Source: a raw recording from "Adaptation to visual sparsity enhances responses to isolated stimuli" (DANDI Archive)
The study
The authors image genetically targeted motion-vision neurons in the optic lobe of living, head-fixed Drosophila by two-photon microscopy while the fly views light and dark patterns. They ask how these neurons adapt to stimulus sparsity, that is, whether contrast changes are rare and isolated or dense.

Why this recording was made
It is one of many, covering several cell types and flies, and was not chosen for what it shows. Mi1 neurons (ON-pathway medulla cells) express GCaMP6f (brighter = more calcium) in a female aged 2-7 days (+;UASGC6f;R19F01). One plane. Top: fluorescence. Bottom: change from each pixel's clip median (grey none, white brighter, black dimmer). First minute (0-59.69 s) of 13 min; 195 frames, each averaging 4 raw frames, at a stated 13 raw frames/s (the file also carries a conflicting rate of 3). Scale, stimuli and stimulus times are not recorded. Background subtracted, smoothed, enlarged 2x, fixed contrast. Large alignment jumps were undone in 44 raw frames; any remaining whole-image jumps are not neural activity. Speckle is photon noise; paired black and white edges may be tissue motion, faint stripes stray stimulus light. No bleaching correction.

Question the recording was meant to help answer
How does Mi1 calcium change with light and dark stimuli, and does this depend on stimulus sparsity?

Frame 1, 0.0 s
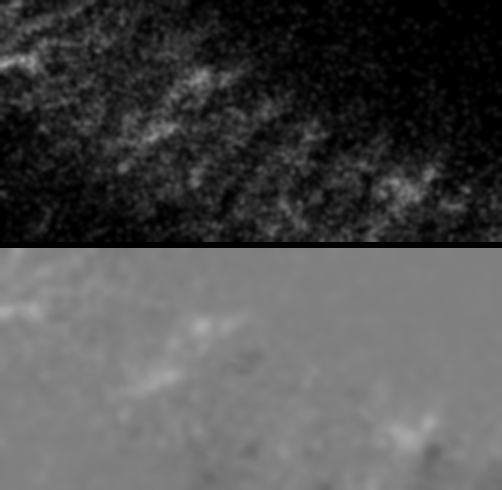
Mi1 neurons, one per column of the fly's medulla, are being read out through GCaMP6f, so brightness here follows intracellular calcium. From other work, each Mi1 sends a neurite across the medulla layers with arbors mainly in M1, M5 and M9/10. When light increases at its point in visual space, the lamina neuron L1 hyperpolarizes and releases less glutamate; this relieves inhibition, partly through the chloride channel GluClα and with a GABAergic contribution upstream (PMC6845231), and Mi1 depolarizes, lets calcium in and excites T4 motion detectors. Darkening should do the opposite. The experiment asks whether this response changes when contrast events are dense rather than isolated, as it would if Mi1 or its surround circuitry adjusts gain.

At the start, calcium is uneven across the array. Labelled neurites and arbors form a broad oblique band of dim, streaky patches, probably parallel columns cut by the plane, though single cells and layers cannot be assigned. A few patches sit above their own median: two in the middle of the band and one at each end, while most of the rest is near baseline. These columns may be answering local brightening or be spontaneously active; without stimulus times I cannot say. The bright patch at one end borders a dark one, so tissue displacement may contribute there.

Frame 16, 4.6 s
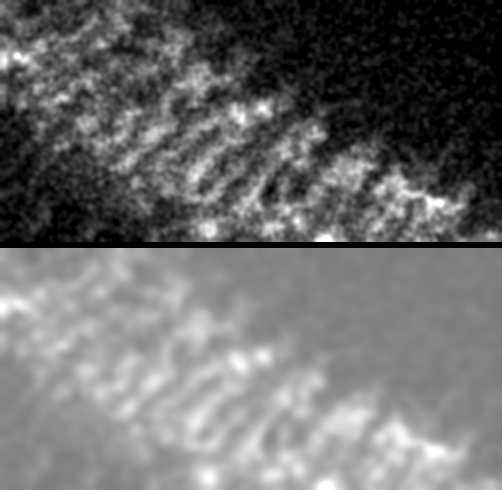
The Mi1 array has just switched from patchy activity to a nearly synchronous calcium rise. Earlier, a weaker response moved unevenly through the columns: calcium was highest at one end of the band at 0.3 s, mid-band at about 0.6 to 1.2 s, and rose only weakly and latest at the other end, then sank close to baseline by about 3 s. That succession may be a weak stimulus passing over the visual map, or simply uneven input. A small group at the band's lower edge rose first, from about 3.4 s, with some neighbours joining by 4.0 s; by 4.3 s almost every labelled neurite was above its median, and by 4.6 s calcium had climbed further.

The rise fills the existing parallel streaks without paired dark edges, which argues against tissue motion and strengthens the reading of columns cut lengthwise. The dim tissue beside the band brightens only slightly, so stray light cannot explain most of it. The simplest guess is light increasing over a wide area, releasing many Mi1 cells from L1's glutamatergic inhibition within about one averaged frame. Shared state-dependent drive remains possible, and sparsity adaptation cannot be judged from one such event.

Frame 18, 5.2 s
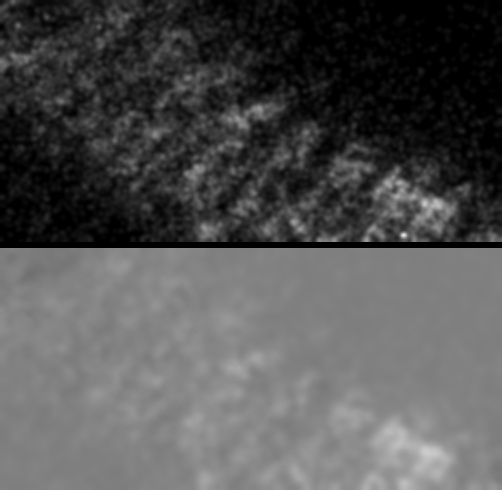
The Mi1 array is now clearing the calcium from its shared rise, but not at the same rate everywhere. Fluorescence had dropped substantially across the band by 4.9 s, and by 5.2 s most neurites were only slightly above their median. That is about as fast as GCaMP6f itself decays, so strong drive to most of these cells probably ended around 4.6 s. Mi1 is known to respond transiently to ON steps, so either fading of its own response or renewed L1 inhibition at light offset could end it.

Neurites at one end of the band stay clearly elevated, keeping about half of their 4.6 s excess. A larger peak alone does not explain this, because a bright spot at the opposite tip was similarly strong at 4.6 s yet is now nearly at baseline. Those columns probably received longer or later input, perhaps from a different part of the visual scene, though slower local calcium removal is possible. Calcium has not yet dipped below its median across the array, so whether these cells fall under their baseline after a response is still open.

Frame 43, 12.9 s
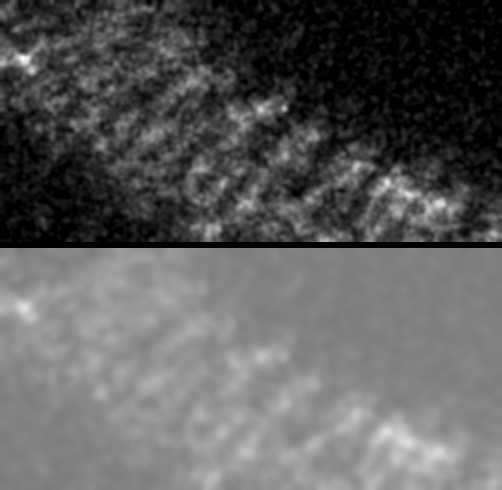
Calcium in the Mi1 array is now rising and falling together again and again, so the shared rise at 4.6 s was not a one-off. The labelled neurites have gone through four more shared responses, peaking near 6.5, 8.6, 10.6 and 12.6 s with low points near 5.8, 8.0, 9.8 and 12.0 s, and at 12.9 s calcium is already falling again. This is a regular cycle of about 2 s, perhaps full-field light and dark alternating to relieve and restore L1's inhibition, but rhythmic state-dependent drive is not excluded.

At the low points the neurites fall slightly below their median. Darkening could cause this, but the median includes responses, so the cells may simply be returning to rest.

The end that stayed bright at 5.2 s clears late in each of these cycles, which favours a stable difference in input timing or calcium clearance over chance. The four rises, measured from the preceding trough, agree within about a fifth, so no clear adaptation shows yet.

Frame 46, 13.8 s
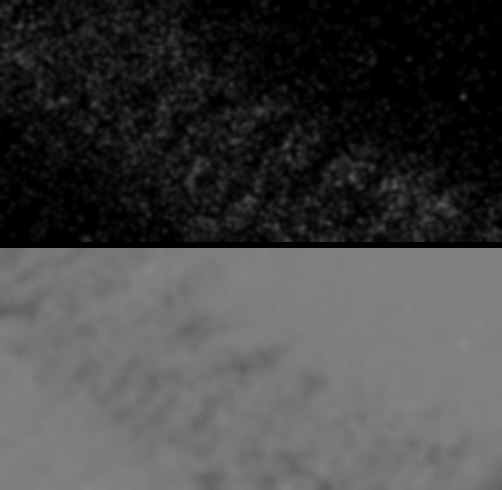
The Mi1 array has finished another shared calcium response, and the columns are now at a low point. Calcium falls steadily from 12.9 s, passes close to the median in most neurites by 13.5 s, and is slightly below it along much of the band at 13.8 s. That smooth fall over several hundred milliseconds is what GCaMP6f would show if drive had largely stopped by about 12.9 s. This trough comes about 2 s after the one at 11.7 s, which strengthens the case for a regular cycle but still does not separate light-driven from rhythmic internal drive.

Columns toward one end clear last, remaining slightly elevated at 13.5 s, whereas a comparably bright patch at the opposite tip has already dipped. Peak size alone therefore probably does not set the lag; later input or slower calcium removal could.

The dip follows the labelled neurites, so it is cellular, but it could be return to rest or renewed L1 inhibition.

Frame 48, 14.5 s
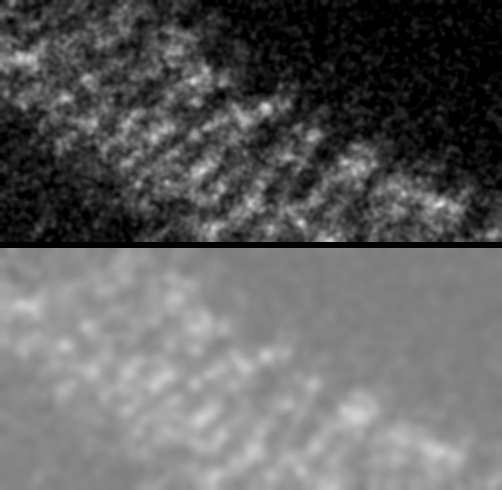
The Mi1 array has fired its next shared calcium response, and the onset is much sharper than the decay before it. Calcium is still low at 14.2 s, with the dip slightly shallower than at 13.8 s, so the cells had stopped falling; this need not be their resting level, because the previous trough near 12.0 s went a little lower, and GCaMP6f may miss further hyperpolarization. By 14.5 s, one averaged frame later, neurites across the whole band are well above their median. This fits near-simultaneous release from L1's inhibition by wide-field brightening, followed by calcium entry; slower clearance would then shape the fall.

The response at 14.5 s falls on the 2 s cycle set by those before it. Such regularity favours a periodic stimulus, but internal rhythm is not excluded. Both ends of the band rise within the same frame, so a delayed onset longer than about 0.3 s is unlikely to explain the late-clearing columns here; longer drive or slower calcium removal fits better.

The response fills the parallel streaks much more than the surround, arguing against stray light as its main source.

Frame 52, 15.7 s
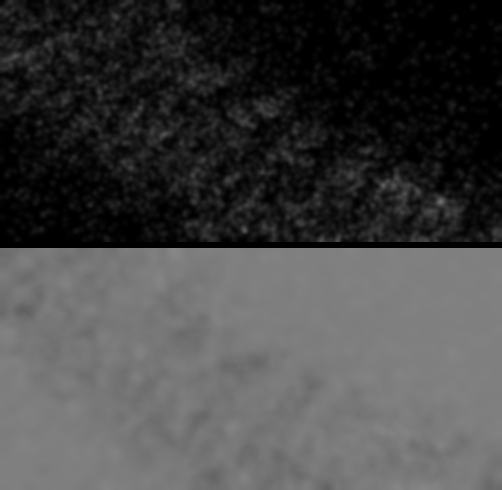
The Mi1 array has completed another calcium response and fallen below its median, but one end ran later than the rest. Most mid-band neurites change little between 14.5 and 14.8 s, then fall sharply by 15.1 s and reach their median by about 15.4 s. At the late-clearing end, calcium is still climbing at 14.8 s, remains clearly elevated at 15.1 s and slightly so at 15.4 s, and dips by 15.7 s.

Because calcium was still building there, slower removal alone cannot explain the lag. My previous note leaned too far that way: input that is longer, or later by up to about one averaged frame, now fits better. Columns viewing different parts of the scene could receive brightening at slightly different times, though regional differences in Mi1 drive remain possible.

The dip recurs about 2 s after the 13.8 s low point, so the array falls to a similar level between cycles. Whether this is rest, and whether renewed L1 inhibition helps end the response, remain unresolved.

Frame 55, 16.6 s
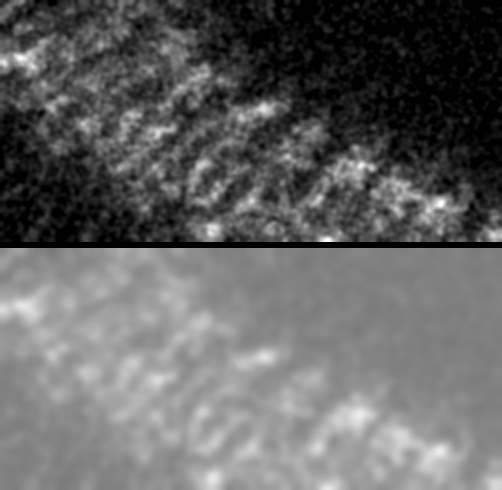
The Mi1 array has started another shared calcium response, about 2 s after the one at 14.5 s. Calcium was still falling at first: the dip along the neurites is deeper at 16.0 s than at 15.7 s. Lingering GCaMP6f decay or renewed L1 inhibition could explain that further fall.

At 16.3 s the neurites rise only modestly, with one column cluster toward an end slightly ahead. By 16.6 s nearly all are strongly elevated, as expected if calcium entry and GCaMP6f binding build after L1's inhibition is released.

The dim tissue beside the band is already about as raised at 16.3 s as at 16.6 s. It contains thin labelled processes, and the unlabelled tissue on the band's other side does not brighten, so this early rise cannot simply be taken as stray stimulus light. Better support for light-driven cycling comes from L3 lamina neurons of another fly in this study: their calcium dips on the same 2 s cycle, at nearly the same times as Mi1 rises here. Lamina neurons are known to hyperpolarize at light onset (PMC6845231), so a shared full-field stimulus fits better than internal rhythm, although this fly's own stimulus times are unknown.

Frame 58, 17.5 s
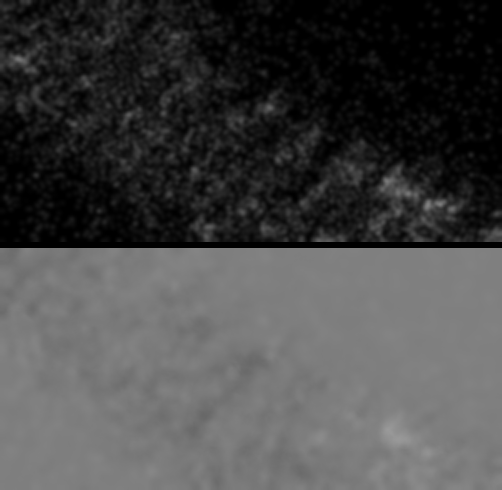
The Mi1 array is clearing calcium from this response along the same course as in the previous cycles. Neurites through most of the band dim from 16.6 to 16.9 s, sit only slightly above their median by 17.2 s and dip just below it by 17.5 s. Net drive to these cells had therefore probably weakened before 16.9 s, with GCaMP6f's own decay stretching the tail.

The late-clearing end lags again, but not uniformly. One column cluster there roughly holds its peak at 16.9 s while its neighbours are already fading, and it remains slightly elevated at 17.5 s when the rest of the band has dipped. A delay repeating in the same cells points to a stable local property, such as where they look in the visual scene or how long their drive lasts, rather than chance.

The dim tissue beside the band is back near its own median by 16.9 s, when the neurites still hold more than half of their excess, so it fades ahead of them as it rose ahead of them. Faster calcium in its thin processes or residual stimulus light could both do this, so it does not fix the time of light offset. Fading of Mi1's own response and renewed L1 inhibition both remain possible.

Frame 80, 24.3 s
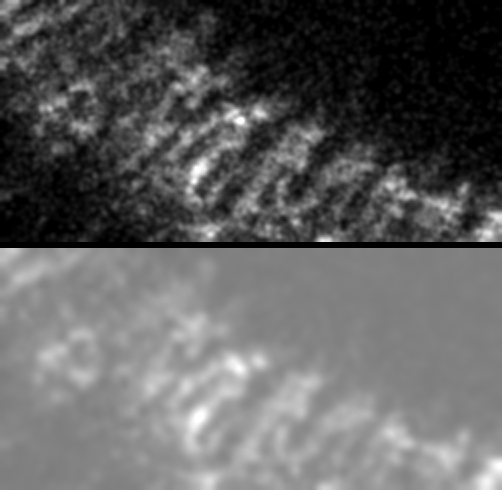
The Mi1 array has left its regular shared rhythm, gone quiet, then resumed activity in separate groups of columns. At 18.8 s, when the 2 s cycle predicted high calcium, the whole band, including the late-clearing end, is instead well below its median. This dip is deeper than the troughs between cycles, so some calcium probably carried over from one rapid response to the next; prolonged darkening could also lower it.

Calcium begins to return gradually at one end from about 19.1 s, while the rest of the band stays low until about 20 s. That end is clearly elevated by 20.6 s, with neighbouring clusters following by 22.2 s and more mid-band columns by 23.1 s. Such a staggered return suggests patterned local brightening. The tissue was displaced between 20.9 and 23.1 s, but the neurite pattern is recognizable once that shift is allowed for, so much of the signal is probably calcium; the filled margins carry no activity.

From 24.0 s calcium jumps through mid-band and the late-clearing end, and by 24.3 s most columns are elevated but unequally so, with two intense spots mid-band. A new stimulus is my guess; sparsity adaptation remains untestable here.

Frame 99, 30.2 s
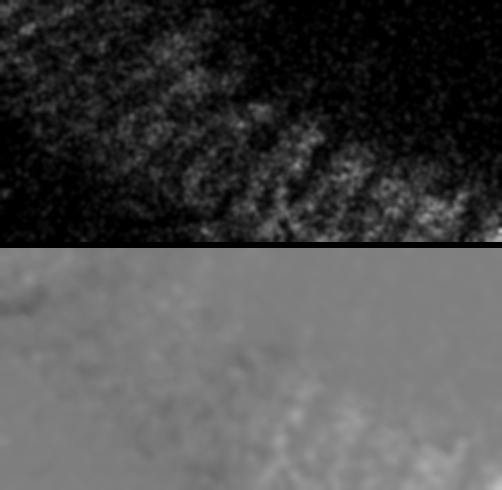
Mi1 columns are now driven region by region, and calcium sweeps along the array instead of rising everywhere at once. Calcium is high along nearly the whole band at 25.2 and 26.2 s, then most of this excess is lost everywhere by 26.8 s. Columns between mid-band and the late-clearing end reactivate first, at 27.1 to 27.4 s; mid-band is strongest at 27.7 s and the opposite end peaks at 28.0 s. Activity then runs back: mid-band peaks at 28.3 to 28.6 s, the next clusters at 28.9 s and the late-clearing end at 29.2 s, a crossing of about 1.2 s. By 30.2 s that end keeps only a faint excess while most columns sit near or slightly below median.

A drive shared by all columns would not readily produce this ordered succession, so it favours a bright edge or bar crossing the visual map one way and then the other, or two such stimuli, releasing L1's inhibition in each column in turn. Separate local flashes are less likely for the return sweep. The neurites keep their layout throughout, and the lower intense spot stays in place and fades with its neighbours, so its brightness is probably calcium. Sparsity adaptation remains unresolved.

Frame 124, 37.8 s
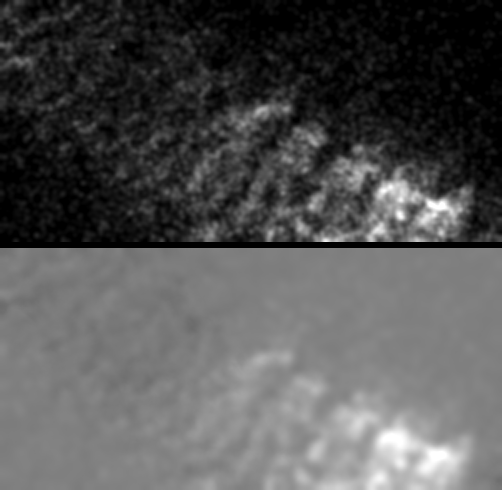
Mi1 columns have fired one isolated local response, gone through a second array-wide pause and restarted locally. At 30.5 s a few neighbouring columns between mid-band and the late-clearing end, together with a small patch at that edge, rise sharply while the rest of the array stays near or below its median; only a faint streak is left by 31.4 s. From 31.7 to 36.0 s nearly all neurites are low. The dip does not clearly deepen over these 4 s, so it probably marks a floor, either rest or sustained L1 inhibition in darkness.

At 36.6 s the same columns and the same edge patch reactivate, with bright swellings along the streaks, as expected if one column, or a few, were activated across several arbor layers. By 37.5 s the late-clearing end has switched on strongly, and by 37.8 s its clusters are strongest, while the first streaks have dimmed and the opposite end stays near its median. This handover supports local brightening at successive points in the scene, moving or flashed separately. The strong restart could reflect recovered gain or simply a stronger stimulus, so sparsity adaptation remains unresolved.

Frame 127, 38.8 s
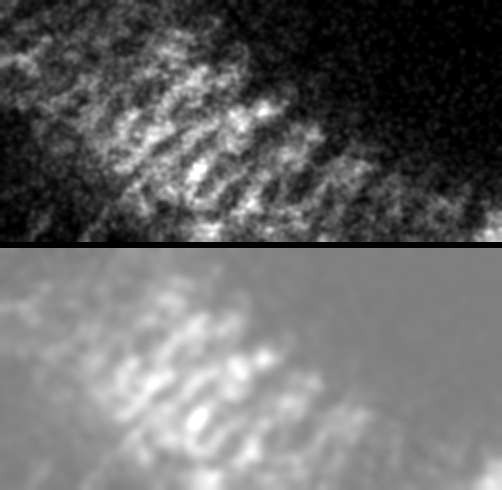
Mi1 columns are switching on one after another, carrying a wave of calcium along the array. At 37.8 s calcium peaks in clusters near one end; strong elevation reaches neighbouring columns at 38.2 s, mid-band at 38.5 s and much of the opposite half by 38.8 s, where the far tip is so far only weakly raised. Behind the front, the first columns sink close to their median within about a second, partly at the pace of GCaMP6f decay.

This orderly advance favours a bright edge or bar sweeping the visual map over the separate flashes I had left open at 37.8 s, with each column released from L1's inhibition in turn. An internally spreading wave is less likely but not excluded. Mi1 is not itself direction selective; T4 is known to compare such timed signals across columns.

A small patch at the starting edge brightens by 38.8 s, possibly a second bright region arriving, or tissue shifting into view.

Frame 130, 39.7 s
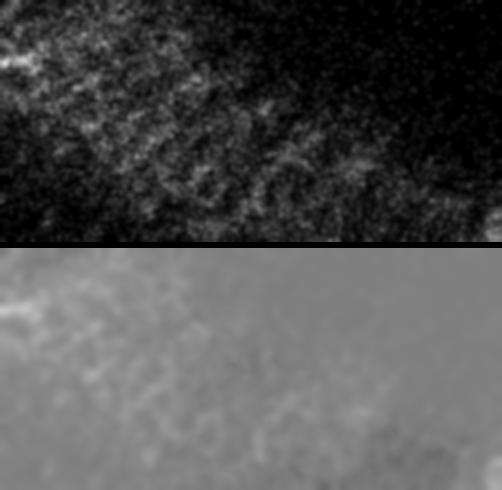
The calcium wave completes its pass along the Mi1 array and dies out. By 39.1 s the far half and its tip, only weakly raised at 38.8 s, are strongly elevated, so the crossing took about 1.3 s from 37.8 s. Columns near the starting end are back near their median by then and slightly below it by 39.4 s, as expected if light decreased there and L1's inhibition returned, though simple return to rest is possible.

Clearance follows the same order as the advance. At 39.4 s calcium grades down from the far end, which keeps most of its peak, through mid-band at about half of its 39.1 s level, to the starting columns; by 39.7 s mid-band is near its median while the far half still holds a moderate excess, strongest in a streak at the far tip. A passing bright bar followed by GCaMP6f decay explains this well, and no separate wide-field dimming is needed.

The small patch at the starting edge stays bright through 39.4 s, then fades without recruiting its neighbours. That weakens my suggestion of a second bright region arriving; isolated local drive or tissue displacement fits better.

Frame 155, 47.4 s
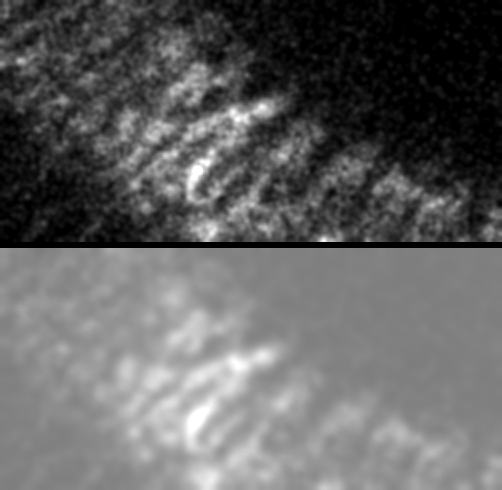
Mi1 columns respond once more as a half-array, fall silent together, then restart from mid-band through the starting half. Most columns have sunk below their median by 40.3 s; by 40.9 s calcium is high again from mid-band through the half the wave reached last, while the starting half stays mostly near its median. The abrupt border between neighbouring columns suggests a light-dark edge in the scene, releasing L1's inhibition on one side only.

All neurites are below their median by 42.2 s and stay similarly low until about 45 s. This third long pause again looks like a floor, and such repeated pauses probably separate stimulus presentations, though this is a guess.

The restart begins weakly around mid-band at 45.8 to 46.2 s. At 46.5 to 46.8 s calcium jumps in mid-band columns, the starting half and the edge patch; by 47.4 s the starting end has lost about half of that excess and mid-band neurites are the most intense. Activity is therefore shifting inward from the starting end, as when a bright region moves over the visual map, and does not simply grow as gain recovers after silence. Sparsity adaptation remains unresolved.

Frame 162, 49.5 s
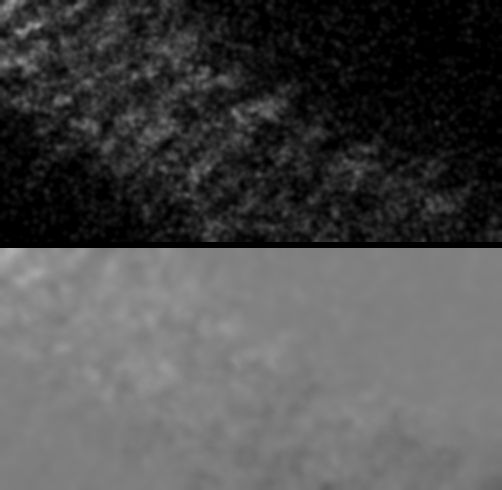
Calcium again moves along the Mi1 array, then becomes shared and collapses. The mid-band peak at 47.4 s shifts toward the far half by 47.7 s and fills much of it by 48.0 s, while the first mid-band streaks dim. That is the same direction as the 37.8 s wave. Columns at the starting tip, which had faded by 47.7 s, reactivate strongly at 48.0 s and their neighbours inward follow by 48.3 s, which favours a second bright region releasing them from L1's inhibition.

By 48.3 s nearly every column is strongly elevated at once and the dimmed columns between mid-band and the starting end have risen again, so a single bar does not explain everything; multiple bars or wide-field brightening could. The starting half is already falling at 48.6 s, when mid-band and the neighbouring far columns are still at their peak, and the whole array then fades near GCaMP6f's decay pace. By 49.5 s the starting half is slightly below median and the far half slightly above, matching its later drive. Sparsity adaptation remains unresolved.

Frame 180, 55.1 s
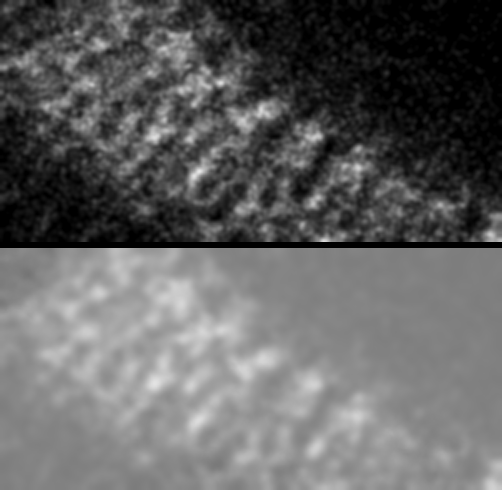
Mi1 columns complete another array-wide pause, then hold a broad, sustained response. The residual activity in the far half is gone by 50.5 s. Nearly all neurites stay below their median through 52.6 s, with little further fall after 50.8 s, again suggesting a floor set by rest or by L1 inhibition in darkness.

By 53.2 s calcium is back in mid-band columns and, less strongly, toward the starting end. Both regions hold a plateau from about 53.5 to 54.2 s, with the far half only moderately raised, and sag slightly by 54.8 s. At 55.1 s much of the far half jumps within a single averaged frame, while the starting tip has weakened and the extreme far corner is near its median. Because the plateau stayed in place before that jump, this looks less like the earlier travelling responses than like new input reaching the far half. Mid-band neurites remain elevated throughout these 2 s, much longer than GCaMP6f decay alone would allow, so sustained or repeated drive, perhaps from a wide bright region, fits better than one narrow bar.

The size of the response after silence could reflect stimulus strength, so sparsity adaptation remains unresolved.

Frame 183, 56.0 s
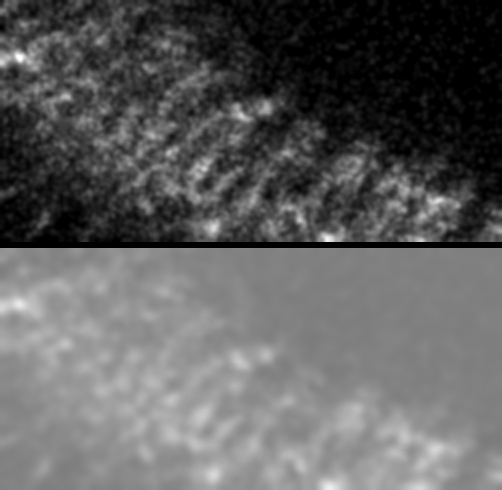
Mi1 columns have just received a brief extra drive that reached the whole array, on top of the sustained response. By 55.4 s calcium has jumped in nearly every labelled neurite. Mid-band columns that had been active for about 2 s roughly double their excess, so neither Mi1 calcium nor GCaMP6f was at its ceiling, and the starting tip, weak at 55.1 s, reactivates strongly. The dim tissue beside the band barely changes, so stray light explains little of this.

The drive was not exactly simultaneous: much of the far half rose first, at 55.1 s, the whole array followed at 55.4 s, and calcium at the starting tip and in a far-edge streak still climbs to a peak at 55.7 s, when mid-band is already fading. Most columns have lost about half of their excess by 56.0 s, compatible with GCaMP6f decay after drive weakens. The later cells probably received later or longer input.

This resembles 48.3 s in reaching every column, but there the starting tip led, so the two events need not come from the same stimulus; several bright regions or wide-field brightening relieving L1's inhibition could produce either. Without stimulus times, continued responsiveness cannot reveal how sparsity alters gain.

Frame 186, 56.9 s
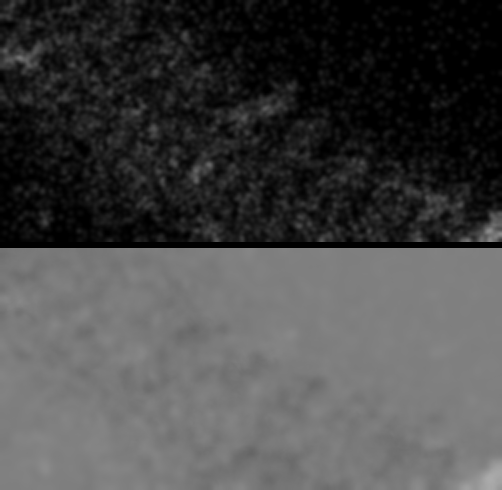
Mi1 columns are clearing calcium together and entering another array-wide low, except for one group at the starting edge. Most neurites have lost much of their excess by 56.3 s, reach their median around 56.6 s and lie slightly below it by 56.9 s, as expected if L1's inhibition has returned or Mi1's own response has faded. The array takes about 1.2 s to fall from its 55.4 s peak to the median, the same as after the 48.3 s peak, so the sustained drive before this peak did not noticeably slow clearance and had probably ended with it.

The starting tip clears last this time, whereas the far half did at 49.5 s, so the order of clearance depends on the stimulus as well as on fixed differences between columns.

The small starting-edge patch brightens as its neighbours fade, peaks near 56.6 s and is still strong at 56.9 s, much as it outlasted its neighbours around 39 s. This recurrence points to a stable local difference in input, perhaps columns viewing a different part of the scene; tissue shifting into the plane could also contribute.

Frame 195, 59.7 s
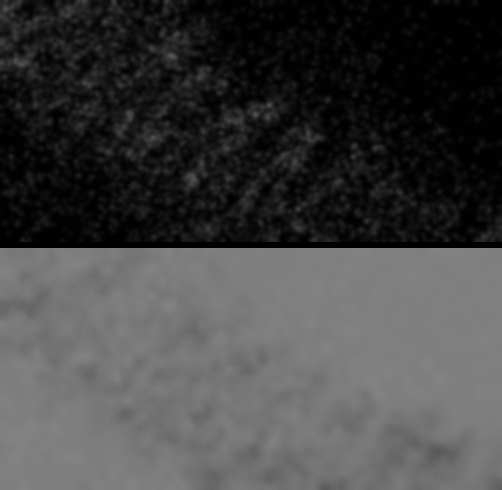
Mi1 columns complete another array-wide pause, and calcium is perhaps just starting to return. The starting-edge patch loses most of its excess between 56.9 and 57.2 s and is dark by 57.8 s. That is about as fast as GCaMP6f decays, so its drive probably stopped abruptly, although tissue leaving the plane could look similar. Columns at the far edge, already slightly below median at 56.9 s, rise briefly on their own to a small peak at 57.5 s, then dip again by 57.8 s, probably a weak local input. The other neurites fall little between 57.8 and 58.5 s, again indicating a floor set by rest or by L1 inhibition in darkness.

From 58.8 to 59.7 s the dip becomes shallower mid-band and in the far half, and faint parallel streaks reappear, while the starting end stays clearly low. This change is near the noise but progressive, and could be weak local brightening releasing L1's inhibition. Larger responses also began near mid-band after the pauses near 35 and 52 s, but none has developed here by the clip's end. Without stimulus times, this minute shows repeated responsiveness, not whether sparsity changes Mi1 gain.

